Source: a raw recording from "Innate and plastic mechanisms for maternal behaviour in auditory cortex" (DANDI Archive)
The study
The authors image calcium in excitatory or inhibitory neurons of the auditory cortex of female mice while playing tones, recorded pup distress calls and calls morphed to be faster or slower. They ask how much of the cortex's sensitivity to pup calls is innate, and how experience with pups and oxytocin shape it.

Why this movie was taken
It is one of many recordings collected to compare responses to different calls across animals and experience; it was not chosen for what it shows and may be uneventful. The C57BL/6 virgin female had been co-housed with a mother and litter; during that time slowed calls were played while her oxytocin neurons were inhibited with halorhodopsin. She was imaged 24 h after her first pup retrieval. Prototypical pup calls (the most common interval between syllables; the label suggests calls 71b, j6a and 61f) were played during imaging, but sound times are not stored. Two-photon imaging in vivo, one grey panel: synapsin-driven GCaMP6f in neurons, brighter as calcium rises with firing. Excerpt of 232 frames, about 0.256 s apart (0 to 59.14 s), from a longer recording; 3-frame running mean, light smoothing, fixed contrast, gamma 0.7. No motion or bleaching correction; scale not recorded; orientation may be rotated or mirrored.

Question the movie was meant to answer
Does fluorescence of auditory cortex neurons change while prototypical pup calls are played, and if so in which cells and when?

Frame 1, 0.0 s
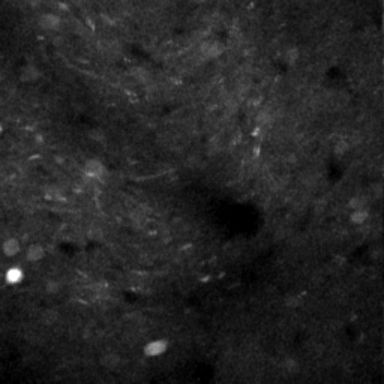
This is a patch of auditory cortex in a living mouse, where excitatory neurons receive tone and call input from thalamus and other cortex, and local inhibitory neurons limit how strongly and how long they fire. Each spike opens voltage-gated calcium channels; calcium binds GCaMP6f, which brightens within tens to hundreds of milliseconds and fades over several hundred, so at this frame rate a burst should appear as a brief rise. Synapsin drives the sensor in both neuron classes, so brightness cannot tell them apart. The experiment asks whether prototypical pup calls recruit these cells after co-housing and first retrieval, with oxytocin neurons silenced during the slowed calls; in other work, oxytocin reduces inhibition and strengthens call responses here.

At the start, most of the tissue is dim: a few faint round somata sit in neuropil threaded with short bright pieces of dendrite or axon, consistent with low resting calcium. Two somata stand out, one compact and saturating, the other oval. They may be firing, but heavy sensor expression or chronically high calcium in an unhealthy cell is equally possible, and one frame cannot decide. The large dark gap is probably a blood vessel or its shadow, and the smaller ones small vessels or unlabelled cells.

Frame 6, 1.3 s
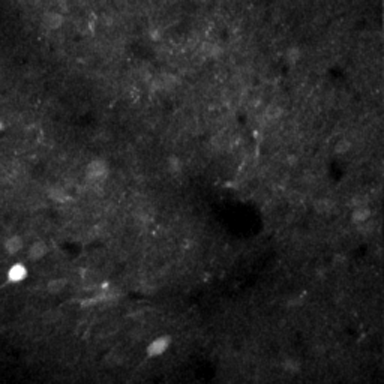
The brain tissue is moving through the imaging plane, so most of the change over this interval reflects different parts of the neurons coming into view rather than neurons firing. Fine neurites are replaced across the whole field within about a second, and somata on the left shift together. The cause is probably a change in posture or breathing, or tissue settling.

The two brightest neurons now each show a thin process leaving the soma, a dendrite or axon brought into the plane. Both somata stay bright for 1.3 s with no clear fade, which argues against a single brief burst and favours repeated firing, heavy GCaMP6f expression or chronically high calcium; saturation would hide changes in the compact one.

Between these two cells, a small spot and adjoining fibres brighten gradually. Local calcium entry is possible, but they change along with the tissue shift, so I would not call this a pup-call response. The faint somata show no convincing transient.

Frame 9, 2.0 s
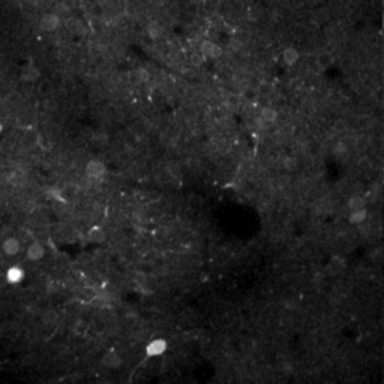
The tissue shifts to a slightly different depth and slows, so most neurites and somata change because other parts of them enter the plane. Most of this happens between 1.5 and 1.8 s, across all the cells together. Somata and neurites sharpen into discrete outlines and puncta, so some of the broad streaks in my earlier notes were probably motion blur from frame averaging.

The oval neuron stands apart. Its soma was steady until 1.5 s and then becomes about half again as bright by 2.0 s, and its process lengthens. Better centring sharpens its edge and may add to this, but the faint somata gain outline with almost no brightness, so a calcium rise is probably starting here. The compact neuron loses its process and stays saturated, which hides smaller changes. A bright cap appears on a small faint soma above them, either a neurite or cell edge entering the plane or local calcium entry.

One dim soma opposite these cells now shows a brighter rim around a darker centre, as expected when GCaMP6f is kept out of the nucleus. One step of brightening cannot yet be tied to a pup call.

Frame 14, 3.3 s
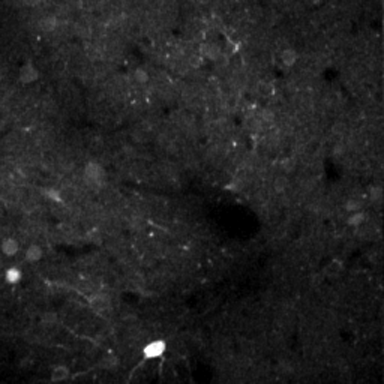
The oval neuron fires strongly enough to give the first clear calcium transient. Its soma gains another two thirds between 2.0 and 3.3 s, about 2.5 times its level at 1.5 s, and both of its processes brighten with it. The rise begins in the cytoplasm: at 2.3 to 2.6 s a bright rim surrounds a dimmer centre, probably the nucleus, which then fills as the soma saturates. Its surroundings have barely changed by 2.3 s, and the faint round pair keeps the same brightness throughout, so a new slice through the cell does not explain it well. The dim nucleus also argues against a sensor-filled nucleus, which in other work marks GCaMP-damaged neurons (PMC9699699).

The imaging plane does move to another depth after about 2.6 s. Neurites are replaced across the field, the bright cap on the small soma fades, and longer branches, a ring-shaped soma near the oval neuron and a branched neurite on the far side of the large vessel appear. The compact neuron dims and shrinks from 2.8 s; its calcium may be falling, but the shift coincides and the two cannot be separated yet.

With no sound times, the burst could be spontaneous or call-driven. No other soma joins it.

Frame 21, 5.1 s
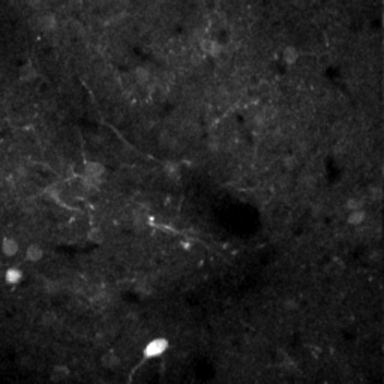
The tissue drifts slowly in depth until about 4.6 s, then moves faster, so thin neurites are exchanged while the faint somata keep nearly the same places. That suggests a shift mainly along depth and smaller than a cell body.

The neurite near the large vessel brightens over more than a second as the branches above the oval neuron fade. By 4.9 s it is joined by a second strand and new spots, and by 5.1 s a long process reaches toward the vessel and a beaded neurite appears beyond it, probably an axon with boutons or a spiny dendrite. Several branches becoming visible together could be one active arbor filling with calcium or several fibres entering the plane, and the movement at this moment leaves both open.

The oval neuron is past its peak and loses brightness slowly, under a tenth in almost 2 s. GCaMP6f releases calcium in less than a second or so (PMC5138832), so calcium is probably being held up by tapering spikes or slow clearance rather than left by one short burst. The compact neuron keeps dimming until about 4.6 s, then recovers slightly as the tissue moves. No faint soma shows a clear transient.

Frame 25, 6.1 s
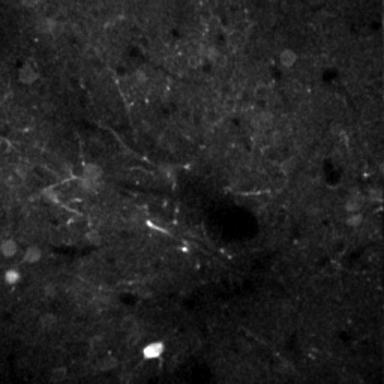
A set of long thin branches brightens together while the cortex moves through the plane, mostly between 5.4 and 5.9 s, before it slows by 6.1 s. The long process running toward the large vessel, a beaded branch above it and another on the vessel's far side all become clearer at once. Branches that far apart could belong to one neuron whose arbor is filling with calcium, but they strengthen during movement, so new slices through separate fibres remain possible.

Some changes are better read as movement. Beside the large vessel, a round spot fades as the end of the adjoining strand brightens, its parallel partner weakens, and a lower spot replaces its neighbour, as when neighbouring fibres cross the plane. Among the left-hand somata, a branched neurite also comes into view.

The oval neuron loses its longer process and shrinks to an angular profile but stays partly saturated, while the compact one dims. Slow calcium decline in both cells fits this as well as being cut farther from their centres. A dim soma across the field becomes rounder and clearer without brightening much, so better centring suffices. No faint soma shows a convincing transient.

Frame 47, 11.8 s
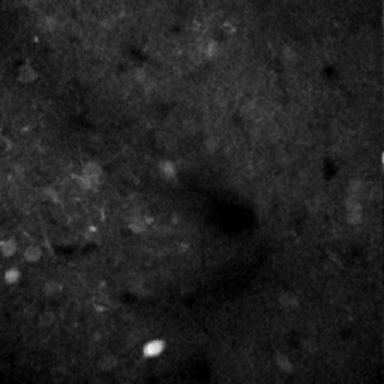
Active neurites and the oval neuron lose calcium slowly during a fairly still period. The cortex shifts until about 7.5 s and then holds nearly the same depth from about 8 to 11 s, with vessels and faint somata unchanged. Over that time the long branches toward the large vessel fade from bright to barely visible, and the strand beside the vessel dims with them. A compact spot between the two brightest neurons, probably a neurite cut crosswise, appears by 7.9 s and loses most of its brightness by 11 s. With the tissue this steady, falling calcium explains the fading better than drift, although a shift finer than a neurite's width could contribute.

Not every branch follows. The branched neurite beside a faint soma is nearly gone by 8.7 s and returns in much the same shape by 10.2 s, so it either left the plane briefly or brightened again.

The oval neuron keeps a thin process at times but loses about a fifth of its signal between 6.1 and 11 s, a slow decline from a transient rather than constant brightness. The compact neuron also fades.

By 11.8 s the cortex moves again. Most neurites blur away, a round soma across the field nearly disappears, and a soma at the vessel margin brightens. That soma may be gaining calcium, but its timing with the movement leaves this unproven.

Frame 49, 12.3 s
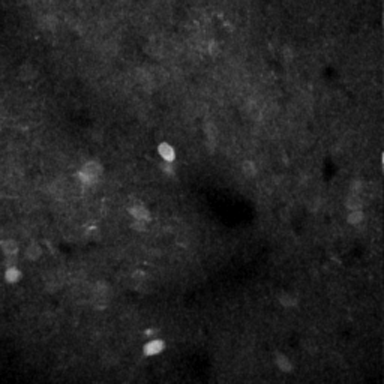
The cortex jumps to a new depth between 11.8 and 12.0 s, then slows, so different neurons come into view. A very bright oval soma appears at the large vessel's margin, where nothing was visible at 11.8 s. Its crisp outline and slightly darker centre, probably the nucleus, are present at once and barely change by 12.3 s. A strong calcium rise in a previously dim cell cannot be excluded, but the rest of the tissue changes in the same step. The small vessel among the left-hand somata narrows and the large vessel's shadow shifts, which calcium in neurons would not explain.

The soma at the vessel margin that I called the best calcium candidate dims to a patch beneath the new cell. It now looks more like a soma, or part of one, passing through the plane. Two round somata fade, others sharpen, and a spot appears beside the persistently bright oval neuron, now slightly dimmer. This mixed pattern gives no convincing call response.

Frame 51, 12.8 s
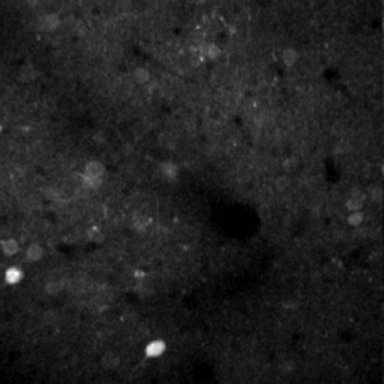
The cortex finishes a brief excursion in depth, so the neurons that vanish now have left the imaging plane rather than gone silent. The very bright soma at the vessel margin is unchanged at 12.5 s and gone by 12.8 s, along with the spot beside the oval neuron. A GCaMP6f signal this strong should fade over several frames. The soma lasted exactly three frames, the length of the running average, so it was probably in the plane for only one raw frame. This corrects my earlier reading of its steady outline as a cell holding still.

With that frame out of the average, faint somata, puncta and small vessels sharpen together, and the oval neuron regains its level from before the excursion with a thin process, as expected if they are back near focus.

The compact soma behaves differently. It doubles between 12.3 and 12.8 s and ends at more than twice its brightness before the excursion, while its faint neighbours only return to their old level. A calcium rise is therefore likely, although the plane has not fully settled and a better-centred slice may add to it. Its coincidence with the movement could mean arousal or a shared trigger, and a call cannot be excluded.

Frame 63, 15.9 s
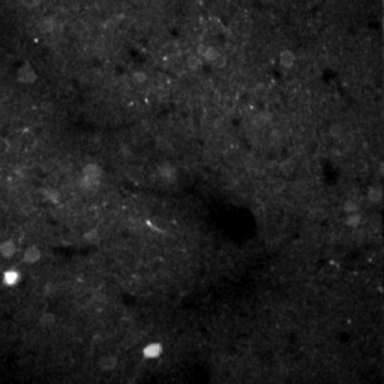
The compact neuron holds high calcium after the excursion, which makes a real burst the best explanation. It saturates by 13.3 s, peaks near 13.8 s and is still bright at 15.9 s. By about 15 s the faint round pair, the small vessel and the large vessel look much as they did at 10 s, yet this soma is nearly three times brighter than then. Its surroundings match, so depth alone does not account for it. The oval neuron meanwhile keeps fading from its earlier transient and becomes angular without its process, so the two bright cells are not active together.

Elsewhere the cortex drifts slowly in depth, and thin branches cross the plane. A beaded neurite, probably an axon with boutons or a spiny dendrite, emerges beside the upper somata by 13.8 s, is longest near 14.3 s and breaks into scattered beads afterward. Arching fibres near the left-hand somata peak later, about 14.8 s. Calcium spreading through a whole branch could look similar, and I cannot exclude it. A short bright neurite also replaces a faint soma and its spots, the two gaps of the small vessel join into one slit, and a thin dark branch extends from the large vessel, all as drift would produce.

A dim triangular soma, perhaps pyramidal, becomes clearer. The faint somata stay quiet.

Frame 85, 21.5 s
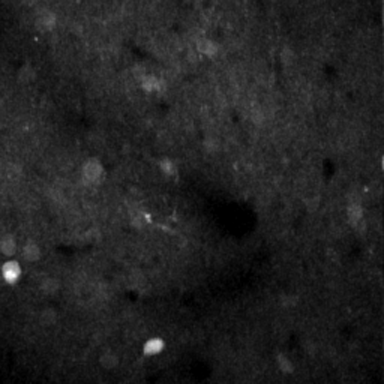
The compact neuron's calcium falls slowly after its burst. It loses about half its signal between 15.9 and 20.5 s and turns mottled, although its faint neighbours, the strand and the small vessel look nearly the same at both times. A small depth offset could add to this, but the fall is gradual across the whole interval. It takes far longer than GCaMP6f needs after one burst, so spikes probably taper off or calcium clears slowly in this cell. The oval neuron also keeps fading.

The cortex makes a shallow excursion in depth around 18.7 s and mostly returns by 20.5 s. The strand near the large vessel fades as a neighbouring spot brightens, then regains its shape, while the small vessel splits into two gaps and rejoins, so these changes do reflect the plane.

At 21.2 to 21.5 s the cortex moves farther and the compact neuron brightens again, as a broad soma with a saturated lower part, probably two depths blended by the running average. A second calcium rise may be starting, but the shift prevents a firm reading. Somata beside the large vessel and among the upper cells also brighten as the triangular neuron fades, and none is a convincing call response.

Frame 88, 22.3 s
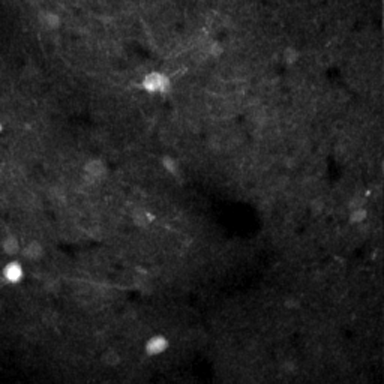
The cortex keeps moving in depth and slides slightly sideways, bringing a bright neuron with processes on both sides of its soma into the plane among the upper cells. Its soma is only a dim patch at 21.5 s, gains a rim and a short process by 21.8 s, then brightens sharply by 22.0 s. That patch, which I listed as a brightening soma, was therefore probably this cell's edge. A calcium rise filling soma and dendrites could look similar and may add to the signal, but arching fibres appear around it as the strand near the large vessel fades, so recentring is likelier.

The compact neuron rounds up and saturates by 21.8 s, at more than twice its brightness a second earlier, and a long thin neurite, possibly its own, then emerges in line with it. Its outline also grows, so the plane is cutting it closer to its middle, and a second burst and better centring probably combine. This does not undo its earlier decline, which happened while its surroundings matched. The faint round somata beside it barely brighten, so there is no sign of a shared call response.

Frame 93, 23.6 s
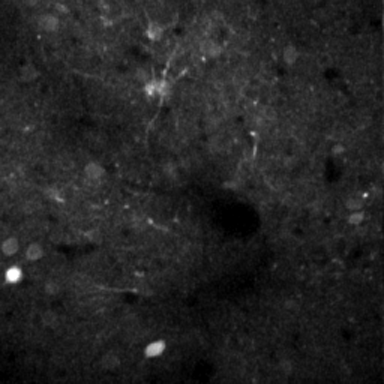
The cortex keeps moving in depth, and the plane passes from the middle of the bright upper neuron toward its surface, where its dendrites leave. Its soma is still full and bright at 22.8 s, then turns patchy while processes appear above and below, clearest at 23.6 s. A calcium wave from soma into dendrites could give the same order, but the soma also loses its outline, which favours a new slice. The cell now looks multipolar rather than two-sided, possibly an interneuron, though one slice cannot settle its type.

Near the large vessel, a ring-shaped soma with a dark nucleus emerges by 22.5 s and gains a thin process at 23.0 s. It then fades as a bright neurite sharpens just beyond it, probably its own dendrite. A tapered, perhaps pyramidal soma comes and goes too, while a second branched cell appears above. The faint round pair gains sharper outlines with little brightening, so no call response is evident.

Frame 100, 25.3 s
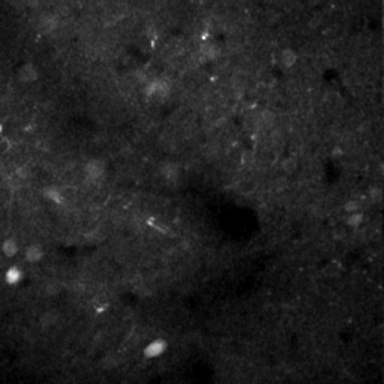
The cortex keeps moving in depth, fastest between 23.8 and 24.6 s, and carries the bright upper neuron out of the imaging plane. Its dendrites thin by 24.1 s and are gone by 24.6 s, while its soma remains as a diffuse patch that barely fades through 25.3 s. Decaying calcium could dim the whole cell, but a lingering blur without an outline fits out-of-focus light from a soma just past the plane. The branched cell above it shrinks to a short bright neurite in the same period.

Near the large vessel, the neurite is joined by a second parallel strand and a separate spot, then all weaken. This makes my suggestion that it was the ring-shaped soma's own dendrite less secure, since several branches may run there. A bright spot grows beside a faint upper soma without that soma brightening, and another piece appears between the compact and oval neurons, probably neurites entering the plane. The faint round pair stays dim, so no call response is evident.

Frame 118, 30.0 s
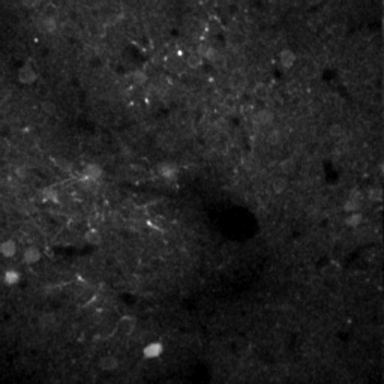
A long neurite, or several branches of one arbor, becomes active while the cortex drifts little. The thin process running from the upper cells toward a faint soma by the large vessel appears by 26.1 s, is clearest at 26.9 s and is gone by 28.4 s, and a beaded branch above it and another on the far side of the vessel brighten and fade with it. Somata, small vessels and the strand beside the large vessel look the same at 26.9 s as at 20 s, when these branches were invisible. Calcium entry along the arbor therefore explains the rise better than a new slice. The fading is less clear, because the cortex moves again at about 28.2 s. The tapered soma on the left shows and loses a process over the same period.

At 29.4 to 30.0 s a dense mesh of fine neurites lights up among the left-hand somata. Part of it has the shape of the branched neurite seen there near 10 s, but it is now brighter and wider. The plane shifts in the same step: ring-shaped somata and small vessels sharpen and the faint round pair moves sideways without brightening. Synchronous calcium entry and a new slice both remain possible.

The compact neuron continues to dim. No soma gives a clear call response.

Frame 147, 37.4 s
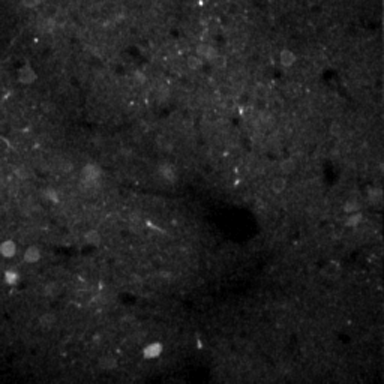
The outer neuron of the faint round pair gives a clear calcium transient, probably from repeated firing. It is dim through 32.3 s, then climbs to nearly three times its resting brightness by 33.5 s, when a dendrite emerges from its soma, and fades to about a quarter of that rise by 37.4 s. Its neighbour does not change. At 34.8 s nearby neurites regain much of their 30.0 s pattern, yet this soma remains clearly brighter, so movement explains it poorly. The fall, with a time constant of about 2.5 s, is too slow for one brief burst and suggests tapering spikes or slow calcium clearance.

The compact neuron rises too. Between 34.8 and 36.1 s its soma becomes nearly twice as bright and then starts to fade, while the surroundings match closely and the outer cell keeps falling. This is probably a second, separate burst, though the cortex moves slightly as it starts.

The neurite mesh is strongest near 31 s, with branches converging beside a blurred soma, then fades over 2 to 3 s. It does not return with the other neurites at 34.8 s, so dendritic calcium is plausible. Beaded branches among the upper cells at 33.8 s, then an arching fibre, look more like slices entering the plane.

With sound times missing, spontaneous firing and a call response are equally open.

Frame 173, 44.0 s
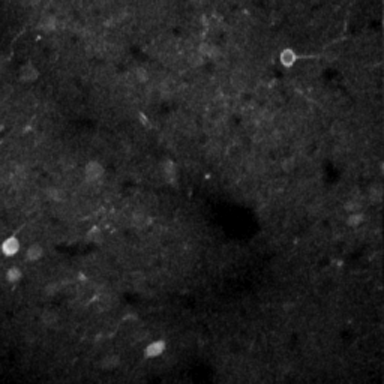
Two neurons show calcium rises that look like real firing. The outer cell of the round pair falls almost back to its resting level by 41 s, then rises again from 41.5 s and peaks at 42.2 s, about as bright as its first transient, with a dendrite leaving its soma. It sags a little by 43.3 s and brightens again at 44.0 s, so it is probably firing in successive bursts. Its neighbour hardly changes. A second rise in the same cell makes movement a weaker explanation.

Across the large vessel, a dim soma that has kept its place and outline lights up between 43.5 and 44.0 s, to about two and a half times its resting brightness and still climbing. Its cytoplasm forms a bright ring around a darker nucleus, and a straight dendrite shines beside it, with a second piece of branch farther out. A faint trace of the straight process at 41.7 s suggests it was already near the plane, so calcium entry during a burst fits best, although neurites elsewhere change with movement.

The two cells begin to rise about 2 s apart and other dim somata stay dim, so few cells are recruited. Pup calls or spontaneous firing could drive either. The compact neuron loses brightness slowly, which fits calcium falling after its earlier rise.

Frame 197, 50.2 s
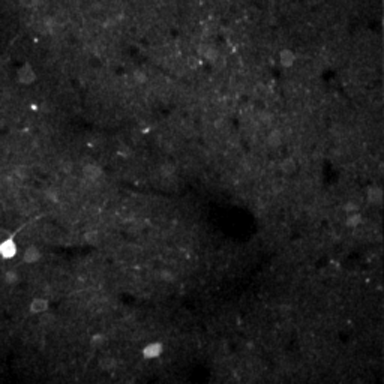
The outer neuron of the round pair fires in repeated bursts, and the latest gives the largest calcium rise so far. Its soma dims from 44.0 to 46.1 s, then rises by nearly half to its brightest yet at 46.8 to 47.1 s with its dendrite, and fades again by 49.2 s. From 49.4 s it climbs steeply and is saturated by 50.2 s, with the dendrite visible much farther. Its neighbour, the small vessel and several bright neurite spots hardly change over that last second, so movement is an unlikely cause.

The neuron across the large vessel peaks at 44.3 to 44.5 s, more than three times its resting brightness, then loses half of the rise within about a second. Its ring and dendrite fade, and the soma stays slightly bright until about 50 s. This supports a burst that ended, with a slow tail.

The oval neuron also becomes active again. It gains about two thirds between 46.1 and 47.9 s, its processes reappear, and it then fades over the next 1 to 2 s while its surroundings match, so a calcium rise is likely.

A ring-shaped soma below the pair emerges at 49.7 to 50.2 s, too recently to separate calcium from a small depth shift. The compact neuron keeps fading. The outer and oval rises near 47 s overlap, but most activity is sparse, and no burst can be assigned to pup calls.

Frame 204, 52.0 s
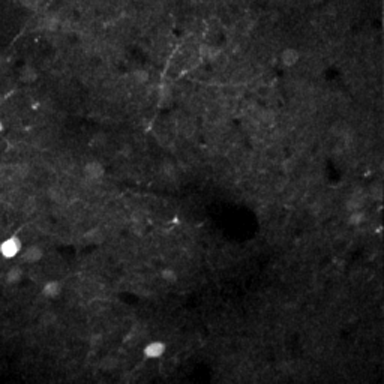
The outer neuron of the round pair holds its high calcium for nearly 2 s, probably through continued firing, while the cortex moves to a new depth around it. Its soma stays saturated, which would hide smaller changes. The visible dendrite shortens from 51.2 s, more likely because it leaves the plane than because calcium falls. The soma's doubled edge at 52.0 s fits a sideways shift blended by the running average.

The oval neuron brightens again, by about a third between 50.4 and 52.0 s, with both processes showing. This resembles its rise near 47 s, and a further burst is likely, although the plane is changing and recentring may contribute.

The ring-shaped soma below the pair fades by 50.7 s, so its earlier appearance was probably a depth shift. A different soma nearby then more than doubles between 50.9 and 52.0 s and gains a thin process. The small vessel splits into two gaps and a beaded, branched neurite appears among the upper cells in the same step, so a new slice is part of this. The soma keeps brightening after the surroundings have stopped changing, however, so calcium may also be rising.

The pair's inner cell and the other faint somata stay dim, so only a few cells are involved.

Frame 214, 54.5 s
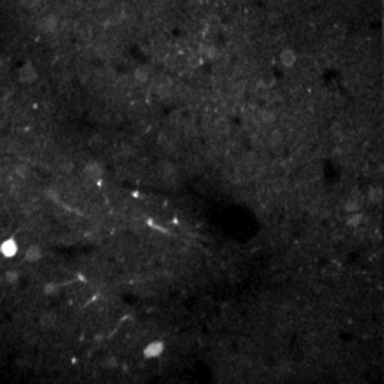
The outer neuron of the round pair keeps its calcium high, now for more than 4 s, which fits continued firing rather than one brief burst. Toward 54.5 s less of its soma is saturated, so calcium is probably beginning to fall. The doubled edge of its soma is gone by 52.5 s, as expected once the sideways shift leaves the running average. Its dendrite stays visible through 53.3 s and then shortens, through a changing slice, falling calcium or both.

The soma below the pair dims steadily after its peak at 52.0 s and loses more than half of its rise. A process ending in a bright swelling appears beside it from 53.8 s, one that was also visible near this place at 30 s, so this part is a depth change. The soma's gradual fade fits calcium decay but may also reflect that shift. The oval neuron fades slowly over the same time, as after its earlier rise.

The cortex drifts in depth around them. The beaded neurite among the upper cells fades by 53.3 s, the small vessel's gaps join into one slit, and an upper soma sharpens into a ring. Other short neurites and bright spots strengthen gradually toward the large vessel. New slices and dendritic calcium could both contribute. The inner cell stays quiet, so there is no response shared by the whole field.

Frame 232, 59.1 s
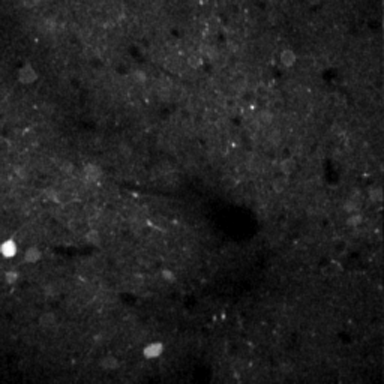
The outer neuron of the round pair ends with its calcium high but falling, after about 9 s. Its soma dips until 55.6 s, then recovers by 56.3 s as its dendrite lengthens, and declines again to 59.1 s as the dendrite thins to a faint thread. Soma and dendrite rise and fall together while the small vessel and inner cell stay the same, so another burst followed by falling calcium fits better than a changing slice. Saturation still hides the true size of these changes.

The short neurites below the pair and toward the large vessel fade over about 3 s. Vessels and faint somata look closely matched at 55 and 57.5 s, so falling dendritic calcium is a good explanation, though a very small drift could do it. Two spots across the vessel appear by 55.3 s, peak near 56 to 57 s and dim, probably steep neurites that were active or crossed the plane.

A soma beside the large vessel emerges by 56.1 s and persists; drift could have brought it in, but a calcium rise remains possible. The compact neuron, which had become the small dim soma below the outer cell, brightens by about half between 58.6 and 59.1 s. This may be a new rise in a cell that has risen before, but it comes too late to judge. The pair's inner cell stays dim. Firing looks sparse to the end, and without sound times it cannot be tied to pup calls.

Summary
In auditory cortex, thalamic and cortical input drives excitatory neurons, while local inhibition limits how many fire and for how long. Spikes admit calcium, which GCaMP6f reports, although synapsin labelling does not separate the two classes. The tissue moves in depth throughout, most at 0 to 3 s, 12 to 13 s and 21 to 25 s, and many neurites and some somata simply enter or leave the plane.

Sparse firing shows through this from the start. The oval neuron rises 2.5-fold at 1.5 to 3.3 s, fades over tens of seconds and rises again at 46 to 48 and 50.4 to 52 s. The compact neuron starts saturated, falls about threefold by 11 s, rises at 12.3 to 13.8, 21 to 22 and 35 to 36 s, and is dim from the mid-40s until a late upturn. The outer cell of the round pair peaks at 33.5, 42.2 and 47 s, then saturates by 50.2 s and stays high, with a dip at 55.6 s, to 59.1 s. A neuron across the large vessel peaks at 44.3 to 44.5 s. Long neurites near 27 s also look active. The pair's inner cell stays dim.

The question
The movie answers this partly. Fluorescence does change in a few neurons. The outer cell is the strongest case: frames at 6.1, 37.4 and 59.1 s show nearly the same plane, yet it goes from dim to saturated while its inner neighbour barely changes. The cell across the vessel is the second. The compact cell is nearly three times brighter at 15 s than at 10 s in a matching plane, and the oval cell's rim-first rise and slow fade also fit calcium.

Whether pup calls caused these rises cannot be answered, because sound times are missing; spontaneous firing is equally possible. Movement could also hide small or brief responses, so dim cells cannot be called unresponsive. Nothing here tests the effect of experience or oxytocin.

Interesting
1. The outer neuron escalates from separate rises to about 9 s of high calcium beside a quiet neighbour. This could mean sustained firing, weak local inhibition or failing calcium clearance. I am confident of the rise, but not the cause. Targeted patch recording during imaging, with and without calls, would separate these.

2. The compact neuron's rises begin close to movements of the tissue. Arousal or body movement could drive it, or a sound could trigger both, but movement also shifts the plane, and three rises are few. Its fading between them is unlikely to be bleaching, since the faint inner cell keeps its brightness. Confidence in the link is low. Recording sound, running and pupil alongside volume imaging would test it.

3. Decays last from about 1.6 s in the cell across the vessel to about 10 s or more in the oval cell, against less than a second or so for calcium release by GCaMP6f (PMC5138832). Tapering spikes, heavy sensor expression or poor calcium clearance could each do this; I cannot choose. The oval cell's dim nucleus argues weakly against nuclear filling. A calcium-independent red marker, an interneuron label and repeat imaging days later would help.

